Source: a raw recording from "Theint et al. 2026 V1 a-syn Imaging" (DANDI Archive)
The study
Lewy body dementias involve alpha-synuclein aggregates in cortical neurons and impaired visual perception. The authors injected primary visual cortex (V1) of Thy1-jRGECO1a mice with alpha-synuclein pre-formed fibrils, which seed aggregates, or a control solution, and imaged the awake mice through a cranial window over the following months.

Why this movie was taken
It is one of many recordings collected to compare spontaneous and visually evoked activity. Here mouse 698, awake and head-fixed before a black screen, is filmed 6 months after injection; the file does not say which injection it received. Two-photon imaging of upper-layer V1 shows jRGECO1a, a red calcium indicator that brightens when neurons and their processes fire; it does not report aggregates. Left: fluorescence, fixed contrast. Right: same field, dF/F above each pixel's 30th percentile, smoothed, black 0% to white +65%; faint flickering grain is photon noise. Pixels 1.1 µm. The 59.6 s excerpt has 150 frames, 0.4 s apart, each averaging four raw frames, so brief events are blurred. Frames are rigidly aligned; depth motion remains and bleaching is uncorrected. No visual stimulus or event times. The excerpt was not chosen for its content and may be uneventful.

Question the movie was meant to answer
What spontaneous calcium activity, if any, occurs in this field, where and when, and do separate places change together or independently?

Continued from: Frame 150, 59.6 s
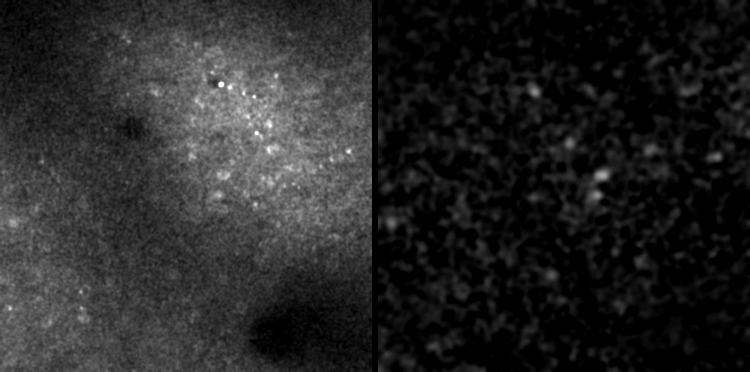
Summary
Upper-layer V1 pyramidal neurons admit calcium when they spike and when synapses drive them. jRGECO1a reports this in cell bodies and in the surrounding neuropil, then dims as calcium is cleared; in Thy1-jRGECO1a visual cortex it can halve in 0.11–0.18 s [PMC6181368]. With the screen black, recurrent, thalamic and arousal-related inputs probably drive the activity.

The network showed shared rises in neuropil calcium of about 10–20% on both sides of the dark lane. Most were brief (1.2, 2.8, 10.0, 34.0, 38.0, 49.2 and 58.8 s) and some lasted over two seconds (5.6–8.0 and 24.4–26.0 s, the latter 5–11%). Lulls separated them (8.8, 15.6, 22.4, 30.4, 40.0 and 53.2–54.4 s). About 0.5 of 30 tracked sites were active on average when neuropil was low and about 2 when it was raised. Some groups reassembled. The puncta-cluster neuron fired with the ring beside the small void and a deeper cell at 3.2, 23.6, 34.0 and 49.2 s, a far-side soma joining at or just after these times. A pair toward the large void fired with a cell deep in the bright territory at 23.2, 32.8 and 50.0 s. Steady puncta did not dim in the lulls, so absorbed light or a large focus shift is an unlikely cause of them. Fluorescence also fell slowly by a few percent over the minute, deepening the late lulls.

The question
Largely answered for this field. Spontaneous calcium activity occurs, as diffuse neuropil changes and as compact, soma-sized signals on both sides of the dark lane. The neuropil changes together across the field (rises at 2.8, 34.0 and 38.0 s; falls at 10.4 and 40.0 s). Compact sites are mixed: most pairs are uncorrelated, but some cells 90–320 µm apart fire together repeatedly (correlations about 0.4–0.8, beyond time-shifted chance), and others fire alone or in neighbouring pairs over quiet tissue (30.0, 32.8 and 46.0 s). Focus changes weaken single events, most clearly near 36.4 s, and 0.4 s frames hide the order of firing. With one mouse of unknown treatment, nothing follows about alpha-synuclein.

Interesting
1. The puncta-cluster neuron repeatedly reunites with the small-void ring, a deeper cell and a far-side soma over 300 µm away. They may form an ensemble sharing recurrent or long-range input; such groups are known in spontaneous activity of mouse visual cortex [PMC8376248]. Fairly sure of the co-activity, unsure of its cause, because a repeated focus excursion could add to it. Test: faster volumetric imaging with a calcium-insensitive reference fluorophore, longer recordings with shuffled correlations, and photostimulation of one member.

2. Strong somatic signals also appear over near-baseline neuropil (30.0, 32.8 and 46.0 s), and some outlast a shared rise by a second or more (51.2–52.4 s), longer than the indicator's decay. Local recurrent input or intrinsic bursting may sustain a few cells. Moderately sure. Test: cell-attached recordings in imaged neurons, plus pupil and running records to separate arousal.

3. Bright puncta stay constant as neuropil rises and falls. They are probably indicator held in lysosomes, as shown for jRGECO1a by LAMP-1 staining in V1 [PMC4846379] and reported in Thy1 lines [PMC6181368]; lipofuscin or cut processes remain possible. Fairly sure they mostly do not report spiking, unsure of their identity here. Test: check their emission spectrum for autofluorescence, image mice lacking jRGECO1a, and stain for LAMP-1. Phosphorylated alpha-synuclein staining could test any link to aggregates.

